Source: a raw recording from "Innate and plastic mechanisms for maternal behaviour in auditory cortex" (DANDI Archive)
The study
The authors image calcium in excitatory or inhibitory neurons of the auditory cortex of female mice during pure tones, recorded pup distress calls and calls morphed in tempo. They ask how much of the cortex's sensitivity to pup calls is innate, and how co-housing with a mother and litter, and oxytocin, affect it.

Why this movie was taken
It is one of many recordings, made before, during and after co-housing and in controls, to compare cortical responses to calls. This is a baseline session of a pup-naive virgin female. In vivo two-photon imaging shows a calcium indicator (type not recorded) in excitatory neurons; a cell brightens as calcium rises with firing. Calls with changed inter-syllable intervals were played; the file name appears to list one prototypical call (71b) and two versions of a non-prototypical one (j1a), but sound times are not stored. Single grey panel, scale not recorded, possibly rotated or mirrored. The clip is 232 frames at about 3.9 per second (59 s), excerpted from raw frames 225-458 of 1220. A 3-frame running mean (0.8 s) and slight smoothing blur fast events; contrast is fixed; motion and bleaching are uncorrected, so whole-field shifts or focus changes can mimic activity.

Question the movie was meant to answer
Which excitatory neurons change brightness while morphed pup calls are played, when, and singly or together?

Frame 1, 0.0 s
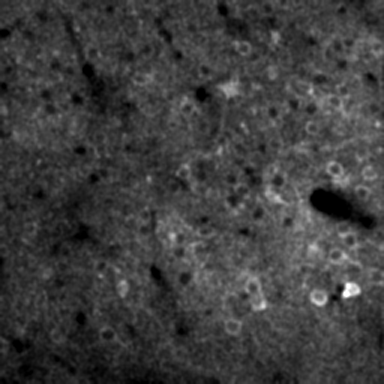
Excitatory neurons in the auditory cortex of a pup-naive female are being imaged to learn how they respond to pup calls before any maternal experience. When such a neuron fires, voltage-gated channels admit calcium, the indicator binds it and the cell brightens; in other work, the signal rises within a fraction of a second and decays over about a second or more, so it reports bursts better than single spikes. Changing the inter-syllable interval probes whether the circuit, through its balance of excitation and inhibition, is tuned to call tempo without prior pup care.

Many labelled cell bodies appear as rings because the indicator fills the cytoplasm and is largely kept out of the nucleus. The haze between them is neuropil, the mesh of labelled dendrites and axons. A blood vessel excludes the indicator and leaves a large dark, elongated gap; smaller dark spots are probably capillaries or unlabelled cell bodies.

Most neurons are dim, consistent with the sparse firing known in superficial auditory cortex. One cell below the vessel is far brighter, its nuclear area partly filled, and its ring-shaped neighbour is moderately bright. One frame cannot separate firing from high expression or an overfilled, unhealthy cell; only later changes in brightness can.

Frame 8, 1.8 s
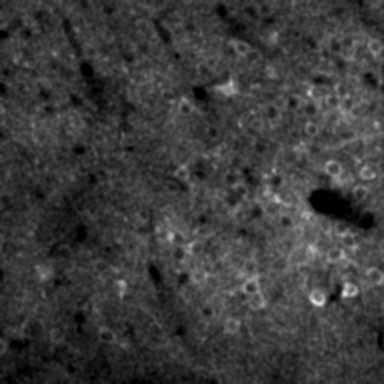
A single neuron is firing, and no group joins it. A cell body tucked against a dim ring-shaped neuron is already bright at the start, peaks near 0.5 s and has faded almost to background by 1.8 s, while the ring it touches hardly changes. A short burst of spikes followed by calcium clearance fits this better than tissue movement, which would affect both cells.

The brightest neuron below the vessel dims over the same time and shows a clearer dark nucleus, yet its ring-shaped neighbour stays steady. A decaying calcium signal therefore probably contributes. The clearer nucleus also weakens the earlier suggestion that the cell is overfilled and unhealthy.

A hazy cell body in the lower part of the field brightens over the first second and stays up, perhaps from modest firing. The field drifts slightly sideways in that second, so a very small depth change could help expose the faint processes that appear nearby, and could explain why one ring-shaped neuron looks more filled. The pattern of vessels and rings as a whole is preserved.

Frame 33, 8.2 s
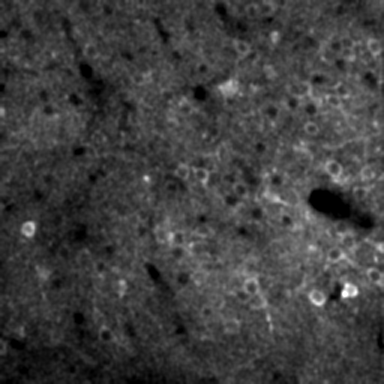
Individual neurons now fire at different times, with no sign of the whole population firing together. The clearest event is at 2.8 s, when the cell body tucked against the ring-shaped neuron, which had fired near 0.5 s, brightens sharply along one edge, then fades almost completely by 3.8 s. Its neighbour and the vessel keep their outlines, so a calcium transient, probably from a short burst, fits better than tissue movement. The same cell brightens again, more weakly, around 5.6 s.

Another cell body, well away from the vessel, flashes near 4.6 s, and a distant ring-shaped neuron brightens faintly with it. At 6.4–7.2 s a thin process, probably a dendrite, lights up beyond the paired cells and is beaded and dimmer by 8.2 s, which could reflect spikes invading the dendrite or local synaptic input. One of the two bright neurons below the vessel brightens over the last two seconds while the other does not, so it is active rather than merely overfilled.

By 8.2 s an isolated ring-shaped neuron far from the vessel is bright, having risen within about half a second while the vessels and other rings stay in place, as a burst would produce. Without sound times, none of this can be assigned to calls.

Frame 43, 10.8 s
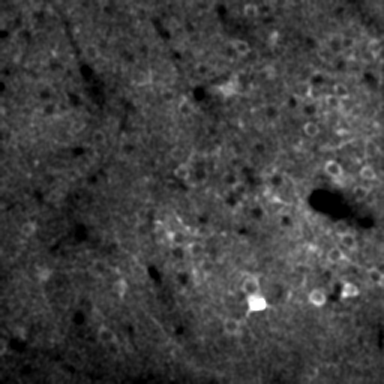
One neuron now fires strongly while its immediate neighbour stays quiet. The cell tucked against the ring-shaped neuron, the one that flashed at 2.8 s, shows a faint outline at 10.0 s, is bright by 10.2 s and fills to the display limit by 10.8 s. Short dendrite stubs light up with its soma, as expected if a burst of spikes opens calcium channels in both. The touching ring barely changes, so a depth shift alone cannot explain this. Fine beaded processes several cell diameters away also brighten from about 10 s; they could be its own branches or belong to cells sharing its input.

The beaded process just beyond the pair fades between 10.0 and 10.8 s as the cell brightens. It therefore probably belongs to another neuron.

The isolated ring-shaped neuron far from the vessel stays bright until about 9.0 s, then fades nearly to background by 10.8 s, consistent with a decaying calcium transient. Its decline precedes the new burst, so these cells are active in turn; whether a call drove either is unknown.

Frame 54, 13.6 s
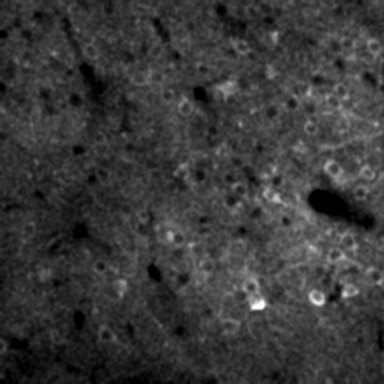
The strongly active cell holds a high calcium level for about two seconds and then starts to recover, as expected if spiking continued, or a large burst saturated the indicator, before pumps and exchangers cleared the calcium. Its soma stays at the display limit from 10.8 to 12.5 s, so any rise or fall within that plateau is hidden. By 13.6 s the side facing the ring-shaped neighbour is dim, while the far edge stays bright, probably because the plane cuts more cytoplasm there. The vessels and rings keep their pattern, so this fade reports falling calcium rather than a change of plane.

Below the vessel, the bright ring holds steady while its partner keeps dimming. That contrast between neighbours fits slow calcium clearance in the partner after its activity near 7–10 s.

A tiny spot between cell bodies flashes at 11.3–11.8 s and is nearly gone by 12.3 s, perhaps a bouton or a dendrite cut crosswise. No group of cell bodies joins the main burst, and the fine distant processes that brightened with it have faded by about 12 s.

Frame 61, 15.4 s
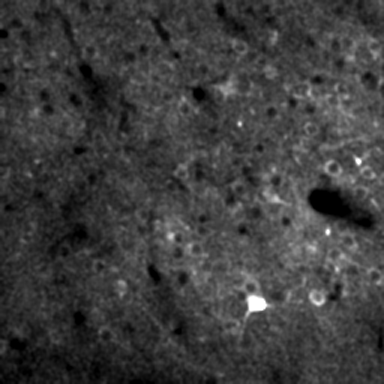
The neuron tucked against the ring-shaped cell fires a second strong burst before its calcium has fully cleared. Its soma keeps fading until 14.3 s, supporting the recovery noted earlier, then brightens by 14.8 s and reaches the display limit by 15.1 s. A dendrite stretches away from the soma as the burst builds, probably because spikes spread back into it and open calcium channels there. The touching ring stays dim. Its brightenings near 0.5, 2.8, 5.6, 10.2 and 14.8 s come at uneven intervals of roughly two to five seconds, and could reflect repeated sounds or spontaneous bursting.

Three tiny spots around the large vessel brighten together at 15.1–15.4 s, perhaps active dendrites cut crosswise or boutons. The vessel and nearby rings keep their outlines, so calcium entry is the likelier cause. Below the vessel, the bright ring's partner has dimmed further beside an unchanged neighbour, so its own calcium has probably kept falling. A thin process elsewhere lights at 14.3–14.8 s and is gone by 15.1 s. Most cell bodies do not join in.

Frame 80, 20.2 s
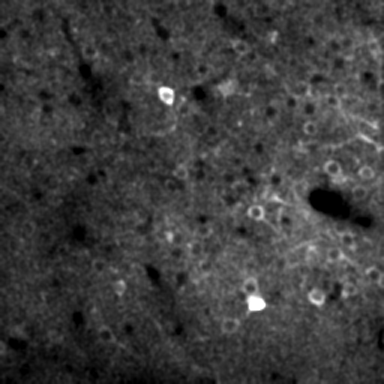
Several separated neurons now become active almost together, the clearest co-active group so far. Between 19.5 and 20.2 s, one cell body beside a capillary brightens almost to the display limit, a ring-shaped neuron near the large vessel lights up with a thin process, and beaded dendrites brighten beyond that vessel. The dimmed partner below the vessel also starts to brighten. Shared input, from a sound or a spontaneous cortical event, could recruit such a sparse set while most cells stay quiet.

The new ring forms around a dark spot that was already there, so calcium probably rose in a neuron already in the plane. Some dark spots I called capillaries or unlabelled cells are therefore nuclei of quiet labelled neurons.

The paired neuron recovers partly by about 17 s, then brightens gradually and refills by 19.5 s with a dendrite visible, suggesting renewed firing that began before the group. The tiny spots by the vessel peak near 15.9 s and fade by 16.9 s, as transients would.

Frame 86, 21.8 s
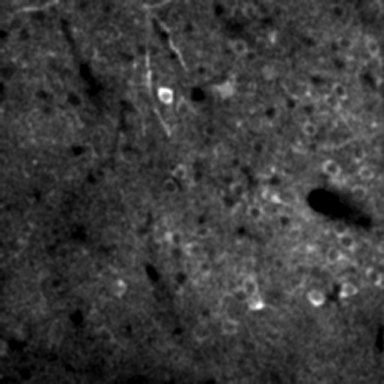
The small co-active group is now recovering, each cell at its own pace. The neuron beside the capillary is at the display limit from 20.5 to 21.0 s, then dims until its dark nucleus shows again. The ring-shaped neuron near the large vessel peaks at about 20.5 s and is faint by 21.8 s. Its dark nucleus stays in place as the ring fades, which supports a calcium transient, with pumps and exchangers now clearing the calcium. The paired neuron shrinks to one bright edge, and the beaded dendrites beyond the vessel fade too. The bright ring's partner below the vessel is slower: it is still brightening, and peaks near 21.5 s beside an unchanged neighbour, as if it fired later or more gradually.

From 21.2 s, long beaded processes light up around the capillary-side neuron. They pass it without visibly joining its soma and strengthen as it dims, so they probably belong to another neuron. They brighten together and run toward a common point at the edge of the field, as branches of one dendritic arbor would. The surrounding rings keep their pattern, so calcium entry explains their appearance better than a shift in depth.

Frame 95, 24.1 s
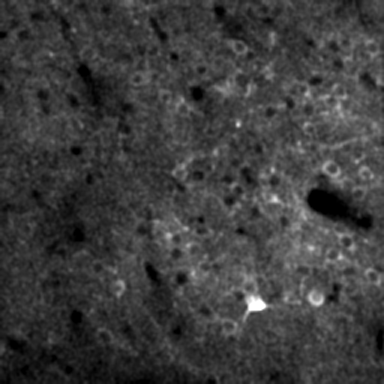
The paired neuron clears its calcium almost completely, then fires another strong burst, this time without the other members of the earlier co-active group. Its soma fades to a faint outline by 23.0 s, brightens slightly at 23.6 s and reaches the display limit by 24.1 s, with two dendrites lit, probably by spikes spreading back into them. Fine processes several cell diameters away begin to brighten with it, as they did at 10 s, so they may be distant branches of the same cell. The touching ring stays dim, so movement is an unlikely cause. Its brightenings since about 5 s have started roughly three to six seconds apart, which could follow repeated sounds but is too irregular to show a rhythm.

The capillary-side neuron finishes its decay, nearly reaching background by 23.0 s. The beaded processes beside it brighten a second time, peaking at 23.0 s, fade by 23.6 s and are gone by 24.1 s. This different time course supports their belonging to another neuron. Below the vessel, the bright ring's partner dims again as its transient ends.

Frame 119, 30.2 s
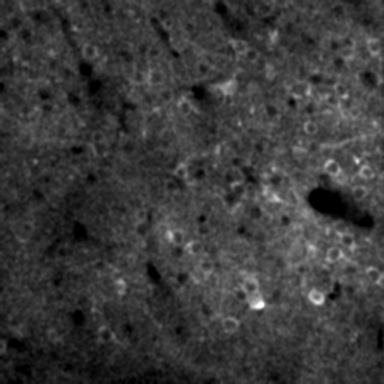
The paired neuron goes through another cycle of firing and recovery, while two other neurons fire together briefly. Its soma is still at the display limit at 25.1 s, retreats toward its far edge by 27.1 s, refills in two small steps near 27.9 and 29.2 s and is dimmer again by 30.2 s. The touching ring hardly changes, so renewed spiking before calcium has cleared fits best. The refill starts within about four seconds of the previous burst.

At 25.1 s, a compact cell body and a distant ring-shaped neuron light up with a tiny spot and a short process. The compact body is the one that flashed near 4.6 s, and the same ring brightened faintly with it then, suggesting that the two share input. Both fade sharply by 26.4 s, while the spot lasts until about 26.1 s.

Tiny spots flanking the large vessel, the same ones as at 15 s, brighten briefly at 26.1–26.6 s and more strongly from 28.2 s, peaking at 28.7 s and dimming by 30.2 s. They rise and fall in step while the vessel and rings stay put, so they are probably branches of one neuron cut crosswise, or boutons of one axon. They stayed dim during the paired neuron's burst at 24 s, so they are unlikely to belong to it.

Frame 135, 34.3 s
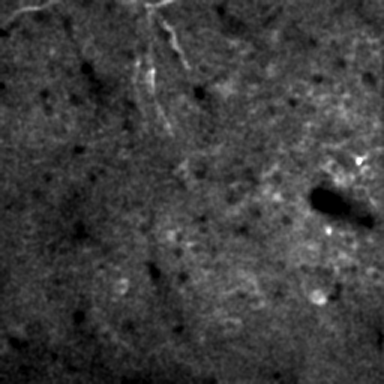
Long dendrite-like processes light up together by 34.3 s, far from the large vessel, after being almost invisible at 33.5 s. They are the same branches that lit up at 21–23 s while the plane was steady, so calcium is probably entering one recurrently active arbor again, through back-propagating spikes or strong synaptic input. In visual cortex, calcium events in the apical tufts of deep pyramidal cells are likewise widespread and closely coupled to the soma (PMC6974354), but no parent soma is visible here. A depth shift begins only as they brighten: by 34.3 s the bright ring below the vessel becomes a filled disc, and the paired cells blur.

Meanwhile the paired neuron clears its calcium, falling to a dim outline by about 32 s, and has not refired by 33.8 s, its longest pause so far.

Two brief local flashes, a spot at 31.0 s that had also lit at 25.6 s and a cluster of spots and short processes at 32.3 s, each fade within a second or so, like small transients.

The spots flanking the vessel brighten at 32.3–33.0 s, dim at 33.5 s and return by 34.3 s, again in step with one another. They did the same when the plane was steady, so repeated calcium entry remains the best explanation.

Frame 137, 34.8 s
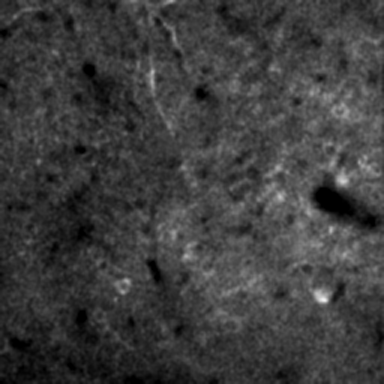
The cortex is probably moving in depth, so this half second says little about new firing. Dark structures that calcium cannot alter change shape: the separate dark patches beside the bright cell below the large vessel merge into one streak, and rings blur across the field. That cell goes from a nearly even disc to one bright edge, while a lone ring-shaped neuron far from the vessel, not the one that fired near 8 s, shows its dark nucleus more clearly.

The long dendrite-like processes stay bright at 34.6 s, with their side branch already weaker, then dim together by 34.8 s. Calcium clearance could contribute, since thin dendrites can clear calcium quickly, but leaving the plane would look the same. One spot flanking the vessel vanishes by 34.8 s and the other nearly does. They had risen in step several times in a steady plane, so they were probably active, but the shift may have cut this last event short. A hazy cell body appearing at the vessel's edge is equally ambiguous. No soma shows a burst as strong as the paired neuron's earlier ones.

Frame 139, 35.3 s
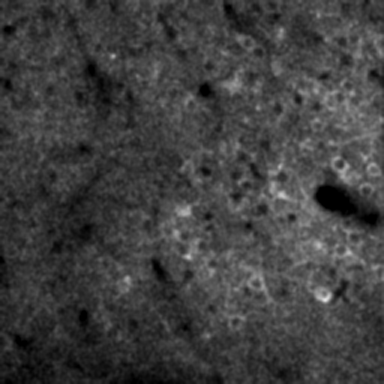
The imaging plane has probably moved back into a layer rich in cell bodies, so the many neurons that emerge here need not have started firing together. Near the large vessel, numerous ring-shaped somata and dark round spots, probably nuclei of dim labelled neurons, sharpen mostly between 35.1 and 35.3 s. Over the same interval the lone ring far from the vessel breaks into blotches, and the dark streak below the vessel becomes branched. Calcium entry cannot reshape a vessel or swap one set of cells for another.

The compact cell body that flashed near 4.6 and 25 s brightens again by 35.1–35.3 s. The shift makes its onset hard to read, but it is brighter than in most earlier frames of this same layer, so it has probably fired.

The long dendrite-like processes are almost gone by 35.1 s as the plane changes, so leaving the plane explains their end better than calcium clearance. The hazy soma at the vessel's edge fades while a ring emerges beside it; frame averaging may briefly superimpose cells from two depths. An angular cell near the vessel, with a tapering process, sharpens too, which the shift alone could explain.

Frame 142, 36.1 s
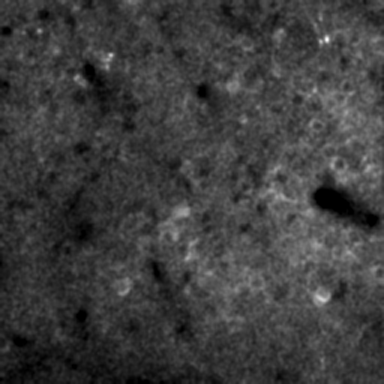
The cortex is probably moving again, carrying the cell-rich layer out of the imaging plane, so the neurons that fade here need not have stopped firing. Near the large vessel, rings and dark nuclei stay crisp at 35.6 s, then blur together by 35.8–36.1 s. The branched dark streak blurs too and the vessels shift slightly sideways, neither of which calcium can cause. The bright cell below the vessel goes from a ring to a crescent, and the lone ring far away partly re-forms, as expected if each is cut at a new level. The compact cell body that had just brightened becomes a hazy patch. The angular cell's soma fades while its tapering process stays visible, so its earlier brightening gains no support as a burst.

Tiny spots in two distant places are better candidates for activity: one beside a smaller vessel, one far above the large vessel. Both brighten by 35.6 s, before most rings blur, and more spots and a thin process join by 36.1 s, perhaps calcium entering dendrites or boutons. The spot far above the vessel also flashed at 28.2 s in a steady plane, which favours activity, though a local depth change could still contribute.

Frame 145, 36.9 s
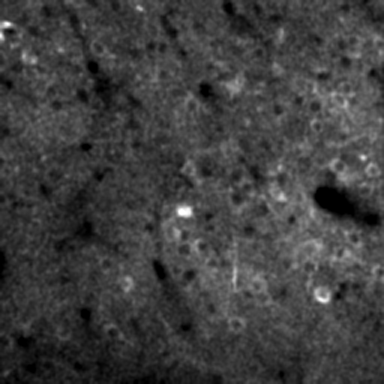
One excitatory neuron has probably fired a burst while the cortex carried the cell-rich layer back into the imaging plane. Its soma is a hazy patch at 36.1–36.4 s, brightens sharply by 36.6 s and reaches the display limit by 36.9 s. Rings and dark nuclei sharpen across the field over the same half second, so refocusing contributes, but neighbouring somata stay dim, which favours calcium entry in this cell. It is the compact cell body that flashed near 4.6 and 25 s, not the paired neuron, and the distant ring-shaped neuron that brightened with it both times rises faintly again. That repeated pairing supports real, shared activity.

A thin, straight process below it, probably a dendrite lying in the plane, is faint at 36.4 s and clear from 36.6 s. It does not visibly join the bright soma, and the shift may simply expose it. A small spot beyond the large vessel, one of the recurrent ones, and a cluster at the far edge of the field also appear by 36.6 s and are equally ambiguous.

The two distant groups of tiny spots dim by 36.4 s, before most rings sharpen, and are nearly gone by 36.6 s. That fits brief transients, though early movement could also remove them.

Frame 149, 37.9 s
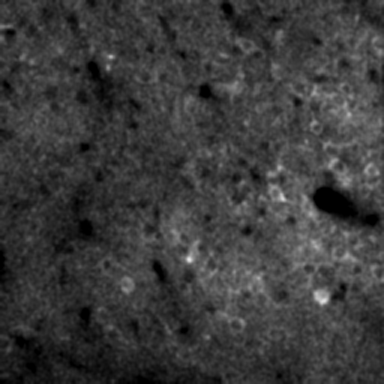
The cortex is probably moving in depth again, and the neuron that had just fired a burst is lost faster than calcium clearance alone would explain. Its soma holds at the display limit through 37.1 s, drops sharply by 37.4 s and is nearly gone by 37.9 s. The same cell took close to a second to fall by half after its flashes near 4.6 and 25 s, so part of this loss comes from the plane. Nearby rings and dark nuclei blur over the same interval, and the bright ring below the vessel becomes a filled disc. The burst itself remains likely, because this cell has lit up with the same distant partner before, but its size and duration cannot be read here. The thin straight process fades on a similar schedule and probably left the plane too.

A small spot with a short tail brightens from 37.4 to 37.9 s, perhaps calcium entering a dendrite, or a process newly exposed. The angular cell near the vessel sharpens into a ring with its tapering corner but brightens little, so it probably has not fired strongly.

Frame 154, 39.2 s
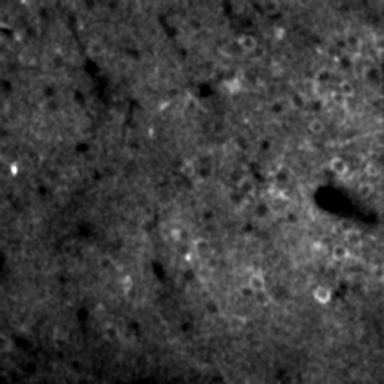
A thin dendrite or a bouton far from the large vessel has probably just taken up calcium. A compact spot much smaller than a soma appears there at 38.1 s, reaches the display limit by about 38.7 s and is still bright at 39.2 s. Its rise starts while the surrounding tissue looks nearly unchanged, which favours activity, and it persists as the plane then shifts. An apical dendrite running toward the brain surface would behave this way, staying in view as a cross-section at several depths.

From 38.7 to 39.2 s the cell-rich layer returns: rings sharpen, the bright cell below the vessel regains its dark nucleus, and the lone ring far away breaks up again. These neurons need not have fired.

Two spots beside a smaller vessel are bright at 38.1–38.4 s and gone by 38.9 s, as a short process and another spot emerge nearby. The spots lie where a group brightened near 35.6 s, so a second brief transient in the same dendrite or boutons is likely, though the changing plane could contribute.

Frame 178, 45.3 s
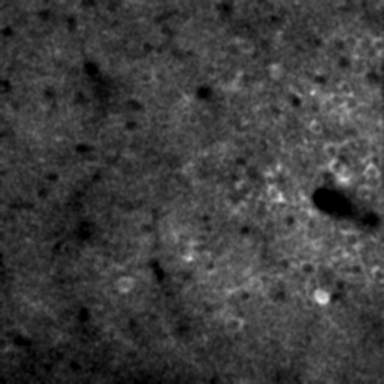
Thin dendrites or axons are taking up calcium briefly and in turn, while most cell bodies stay quiet. The compact spot far from the large vessel is gone by 40.2 s and stays absent at 41.2 s, although the rings and vessels then look much as they did at 39.2 s. That supports a calcium transient that has cleared. The long, beaded processes that light up between two smaller vessels at 41.2 s are the arbor that was bright at 21–23 and 34 s. Its branches brighten together again while the tissue looks steady, and are faint by 42.2 s, so this arbor is probably recurrently active. A short curved process elsewhere flashes at 42.2 s and is gone by 43.3 s.

A cell body wedged between a ring-shaped neuron and the large vessel, the hazy one seen at 34.8 s, becomes a bright patch from about 42 s and is brightest at 45.3 s. It may be firing, but the plane is moving again: the bright cell below the vessel becomes a filled disc, the lone ring far away re-forms and vessel branches vanish. It is not the paired neuron, which lies well away from the vessel and stays dim.

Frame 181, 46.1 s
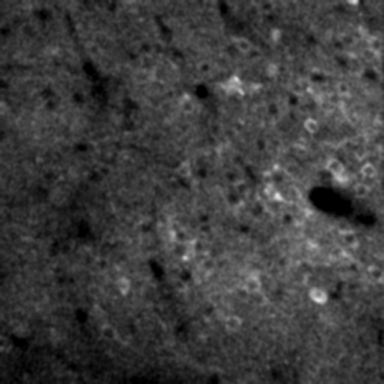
An excitatory neuron, or a knot of its dendrites, beside a smaller vessel is probably taking up calcium. A faint patch there at 45.3 s brightens by 45.6 s into a star-shaped body with short arms and a detached piece, and stays bright through 46.1 s. The arms would fit proximal dendrites filling along with the soma as spikes spread back into them. Much of this rise comes while the bright cell below the large vessel is still a disc, which favours activity, although frame averaging blurs the order.

The plane then shifts: by 46.1 s that bright cell shows a dark nucleus, the lone ring far away turns irregular and thin vessel branches reappear. The shift may therefore have exposed part of the star, and it could explain the ring that sharpens above the large vessel and the spot emerging at the field's edge. The wedged cell beside the large vessel dims only slightly, so its brightness still does not establish firing.

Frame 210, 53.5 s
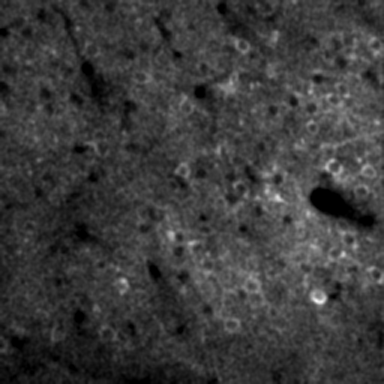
Most excitatory neurons are quiet now, and this quiet is more convincing than before because the cell-rich layer stays in the plane. Its rings and dark nuclei sharpen by 47.4 s and change little through 53.5 s, with no soma firing a strong burst in the sampled frames. A long, thin process above the large vessel stays visible from 48.6 s, so it is probably a dendrite lying in the plane.

The wedged cell beside the vessel fades gradually from about 48.6 s and is nearly gone by 53.5 s, while the ring it touches stays bright. That favours slow calcium clearance over movement and strengthens the case that it had been firing, though slow drift remains possible. The star-shaped body drops to a haze by 47.4 s, as the plane settles, so clearance and refocusing cannot be separated.

Far from the vessel, one tiny spot brightens at 47.4 s, weakens, then flashes more strongly at 50.9 s and is gone by 52.2 s. With the surrounding cells steady, repeated calcium entry into a bouton or dendrite is likely.

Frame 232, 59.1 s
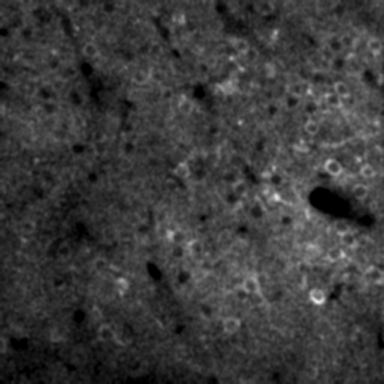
Most cell bodies stay quiet, but two that have fired together before do so again, modestly. Near 55.6–56.1 s the compact cell body active near 4.6, 25 and 36.9 s brightens with the same distant ring-shaped neuron, and both fade by about 57.5 s. The tissue is steady this time, so shared input to this pair is likely. The wedged cell beside the large vessel also re-brightens slightly from 54.5 to 57 s and then fades.

A short, straight process near the upper vessels lights at 55.0–55.3 s, is gone by 56.3 s, returns at 57.1–57.3 s and is gone again by 58.1 s. It is one branch of the recurrent arbor, so repeated calcium entry is likely. Another short process flashes near the field's edge at 57.3 s. Two adjoining spots near the star-shaped body's haze are clear at 59.1 s and could be either active or newly exposed.

Over the clip, the strongest somatic activity came from the paired neuron, which has not refired since about 30 s although its dim outline is in view. Smaller groups were the set near 20 s and the repeatedly co-active pair. Without sound times, neither can be tied to call tempo.

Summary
When excitatory neurons in auditory cortex spike, calcium enters through voltage-gated channels and brightens the indicator; pumps and exchangers then clear it over seconds. Most labelled somata stayed dim, as in the sparse firing known from awake rat auditory cortex (PMC2214813). The exception was one neuron touching a quiet ring-shaped cell. It flashed at 0.5, 2.8 and 5.6 s, then reached or neared the display limit in bursts beginning near 10.2, 14.8, 17.5, 23.6 and 27.4 s, and stayed quiet after about 30 s. Its dendrites were lit at 15.4 s, probably by back-propagating spikes. The brightest cell at the start dimmed over about 25 s, with renewed rises near 7–10 and 21.5 s, beside a steady neighbour. Near 19.5–20.5 s a small group became active almost together, then recovered at different rates. A dendritic arbor lit up at 21–23, 34 and 41.5 s. The plane was steady until about 34 s. It then moved in depth repeatedly until about 46 s, so appearances and losses such as those around 37.9 s need not be firing. By 47–59 s the layer was steady again and activity was weak.

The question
The movie answers this partly. It shows which neurons brightened and when: mainly the paired neuron, with bursts between 0.5 and 30 s (its filled soma and dendrites are clear at 15.4 s, while the touching ring stays dim). A few cells became active together at 19.5–21.0 s. A compact cell body and a distant ring-shaped neuron brightened together near 4.6, 25.1, 36.9 and 55.8 s. Most somata showed no convincing burst, and the whole population never fired together. Depth motion limits events at 34–46 s (compare 34.8 and 36.1 s with 59.1 s). Without sound times, neither call responses nor tempo tuning can be judged.

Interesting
1. The paired neuron burst again and again for 30 s, at uneven intervals of about two to six seconds, then fell silent. This could reflect repeated sounds, intrinsic bursting or slow network rhythms. I am sure of the bursts, but they do not show a regular rhythm. Longer recordings with stimulus triggers and silent trials would separate these causes.

2. The paired neuron and its touching neighbour behaved very differently: one filled repeatedly while the ring stayed dim. Yet fine processes several cell diameters away followed the bursting cell, perhaps its own branches or cells sharing its input. I am confident of the contrast, but the cause is unknown and uneven expression could contribute. Tone and call tuning, tracing of the cell, then paired patch recordings, could test this.

3. The same small sets lit up repeatedly without the rest. One arbor's branches brightened together at 21–23, 34 and 41.5 s, with one branch again at 55 and 57 s. A row of spots along the large vessel rose in step near 15.9, 26.5, 28.7, 32.5 and 34.2 s, probably branches of one neuron or axon. I am fairly sure they were active, since most events fell in a steady plane, but no parent soma was seen. Fast volumetric imaging with a structural marker could trace their somata, and repeated calls could show whether the sets respond to sound.

